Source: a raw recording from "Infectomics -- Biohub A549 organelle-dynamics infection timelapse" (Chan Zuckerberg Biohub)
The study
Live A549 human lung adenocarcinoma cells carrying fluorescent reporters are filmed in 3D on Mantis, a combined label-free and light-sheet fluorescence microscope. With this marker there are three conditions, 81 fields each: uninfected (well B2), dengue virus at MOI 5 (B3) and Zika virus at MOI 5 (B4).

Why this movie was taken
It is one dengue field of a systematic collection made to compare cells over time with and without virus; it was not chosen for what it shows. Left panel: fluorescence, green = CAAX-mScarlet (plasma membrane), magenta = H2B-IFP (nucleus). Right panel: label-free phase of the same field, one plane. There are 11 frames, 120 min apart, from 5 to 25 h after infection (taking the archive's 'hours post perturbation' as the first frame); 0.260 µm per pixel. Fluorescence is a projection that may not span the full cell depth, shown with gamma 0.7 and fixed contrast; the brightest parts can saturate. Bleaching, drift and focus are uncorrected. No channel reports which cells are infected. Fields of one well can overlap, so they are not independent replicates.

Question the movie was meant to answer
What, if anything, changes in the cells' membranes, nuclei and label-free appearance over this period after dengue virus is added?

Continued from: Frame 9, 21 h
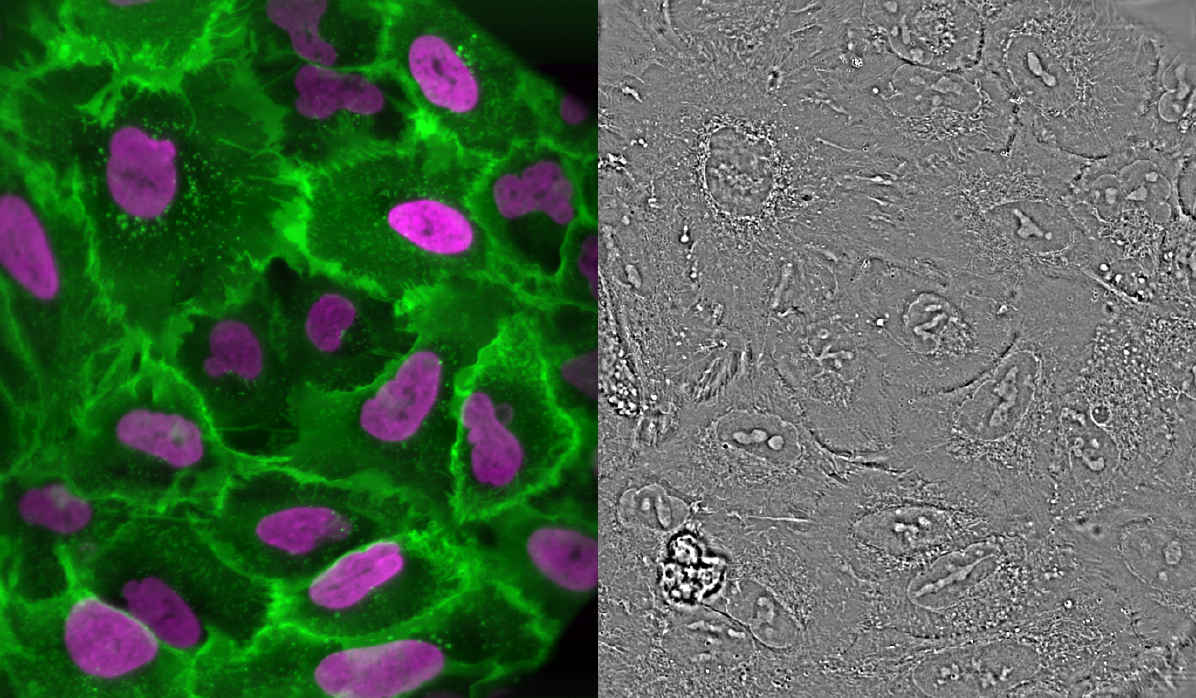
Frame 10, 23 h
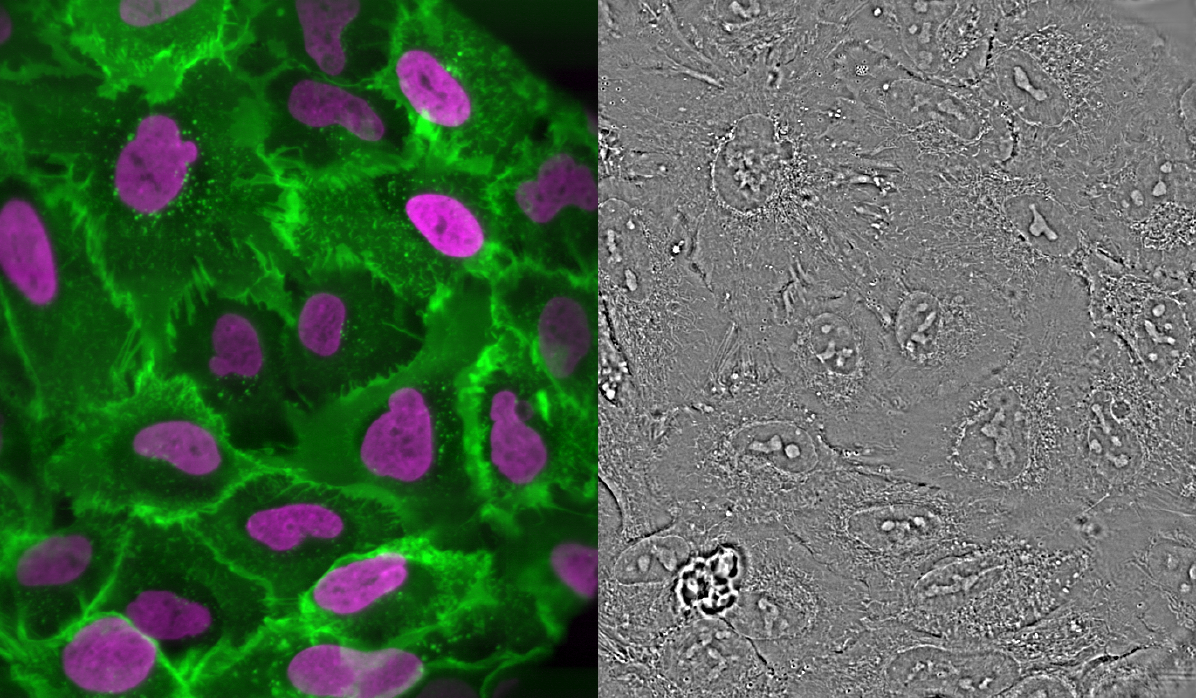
The central daughters are completing their return to interphase. The notched daughter nucleus is now a larger, smooth oval, so that notch was a temporary feature of nuclear re-formation or local pressure. Phase resolves compact nucleoli in both daughters, as expected when ribosomal RNA synthesis resumes. The sister keeps its small attached lobe, so that irregularity is longer-lived. CAAX puncta sit beside each nucleus, probably endosomal or Golgi-derived membrane.

The large flat cell's nucleolus remains in scattered pieces, and its H2B-poor hole is now split into separate slits. A change that lasts two hours without chromatin condensation or rounding makes early mitosis a poor explanation and a change in nucleolar activity or stress more likely.

Around them, cells are still remodelling. The micronucleus-bearing cell has thick, CAAX-rich folds along its border with the central neighbour, probably ruffles or membrane gathered as that edge pulls in. Its nucleus is more sharply waisted, with the swollen micronucleus still beside it. The neighbour's elongated nucleus has become pear-shaped with a rounded lobe, while an upper-edge daughter's nucleus has smoothed.

I see no new mitosis, death or widespread rounding, and these changes do not distinguish dengue from ordinary motility and crowding.

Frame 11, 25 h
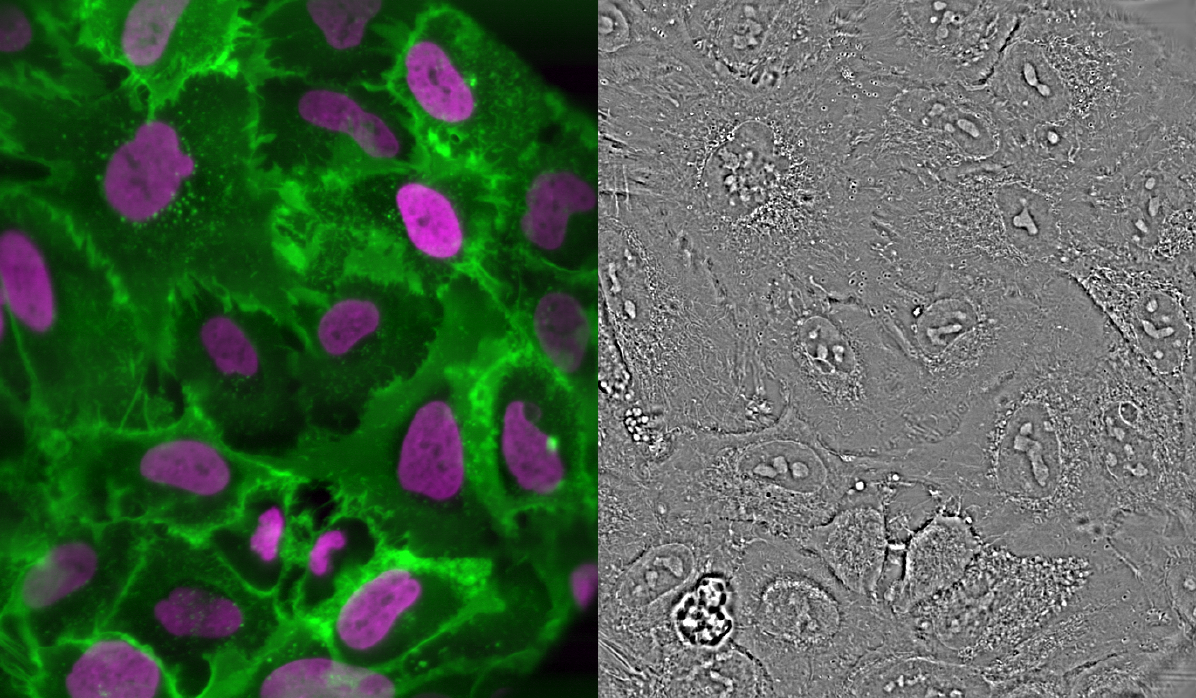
Another cell has very probably divided, this time in the crowded lower centre. Its single bean-shaped interphase nucleus at 23 h is replaced by two short, H2B-dense bars facing each other across a cleft, as expected in late anaphase or telophase. Two thick, finely textured cell bodies flank that cleft in phase, and the mother's shrunken footprint leaves CAAX-positive threads, probably retraction fibres, beside a bare gap. Paired, similar-sized chromatin masses favour division over apoptosis, though no later frame can show respreading.

Beside it, the cell whose nucleus was once deeply lobed is now packed with coarse, bright phase granules that blur its nucleolus. These could be lysosomes, lipid or other vesicles; stress, ageing of the culture or infection could each produce them. The large flat cell's nucleolus remains in clumps and fragments.

The earlier central daughters have settled into interphase. The attached lobe I called longer-lived is no longer distinct, so it was probably a slow-resolving irregularity after mitosis. The pear-shaped nucleus has become a smoother oval, while the micronucleus-bearing cell's nucleus remains notched around its swollen micronucleus, which keeps a faint H2B rim.

From 5 to 25 h these cells migrated, spread and divided without widespread rounding or death. Some may still be infected; the nucleolar and granular changes each affect a single cell and would need an infection marker to interpret.

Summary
A549 cells live as an adherent sheet: actin protrusion and adhesion spread them, contractility and release of old adhesions move them, and rounding prepares them for division. At 5 h a crowded central cluster had irregular nuclei beside open space, and two compact cells at its edge were probably recent daughters, since their nuclei grew as they respread. From 7 to 17 h migrating cells closed the gap, with the largest step between 9 and 11 h; one cell showed blebs at 15 h but joined its neighbours by 17 h. Two central cells transiently gained dense CAAX-rich surface tufts.

Three divisions followed late. A pair of small H2B bodies at 17 h implied a recent mitosis at the upper edge. A central cell was near telophase at 19 h, and its daughters respread by 21 h and regained smoother nuclei by 25 h. A third cell was in late anaphase or telophase at 25 h. Several notched or lobed nuclei reshaped over hours. From 21 h one large flat cell's nucleolus was in fragments, and by 25 h another cell was coarsely granular. I saw no clear new death.

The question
The movie answers partly. It shows membrane remodelling, reversible nuclear reshaping and divisions. CAAX outlines shift with spreading, migration and rounding (compare 5, 15 and 25 h). H2B dims through the whole period, to roughly half or less, and it dims comparably in three uninfected fields, so bleaching or imaging is a better explanation than dengue. Most nucleoli stay compact, but one cell's large nucleolus, stable to 19 h, is fragmented from 21 to 25 h. Granules thicken in one cell by 25 h, and a coarsely granular cell also occurs in an uninfected field at 17 h. Another dengue field has cells packed with vacuoles at 23 h; I did not see this here or in late frames of the three uninfected fields. Widespread rounding or lysis is absent through 25 h. With no infection marker, infection without visible damage, delayed damage and low infection cannot be separated.

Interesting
1. A large flat cell keeps one big nucleolus and two small ones from 5 to 19 h, then shows many small bodies at 21, 23 and 25 h, while its H2B-poor hole splits. It does not round or condense. Dengue and Zika capsid proteins disrupt nucleoli in neurons (PMC5709411), although those experiments did not show more nucleoli for dengue capsid. I am confident of the change, not of a viral cause in one cell. Test with nucleophosmin and nascent RNA labelling alongside dengue antigen, in many infected and uninfected cells.

2. A probable micronucleus swells from about 3.5 µm at 5 h to about 5.5 µm by 21 h. Its H2B dims more than the main nuclei and forms a faint rim that persists at 25 h, with a ring in phase. Swelling dilutes its chromatin; whether its envelope is intact is unknown. Confidence is moderate for a micronucleus, low for rupture. Test with lamin B1, a nuclear-import reporter and cGAS.

3. The deeply lobed central nucleus at 5 and 11 h becomes folded at 15 h and a long oval by 21 h. Its envelope may unfold as cytoskeletal load changes. I am confident of the reshaping, not the cause. Test with lamin imaging and actomyosin or microtubule inhibition.

4. Two of the three late divisions involved dim-H2B, low-CAAX cells, and the central daughters stayed dim. Low expression may be heritable, or reporter load may slow cycling. Inheritance is plausible; the cycling link is weak with three events. Test by lineage tracking across fields and sorting by expression.

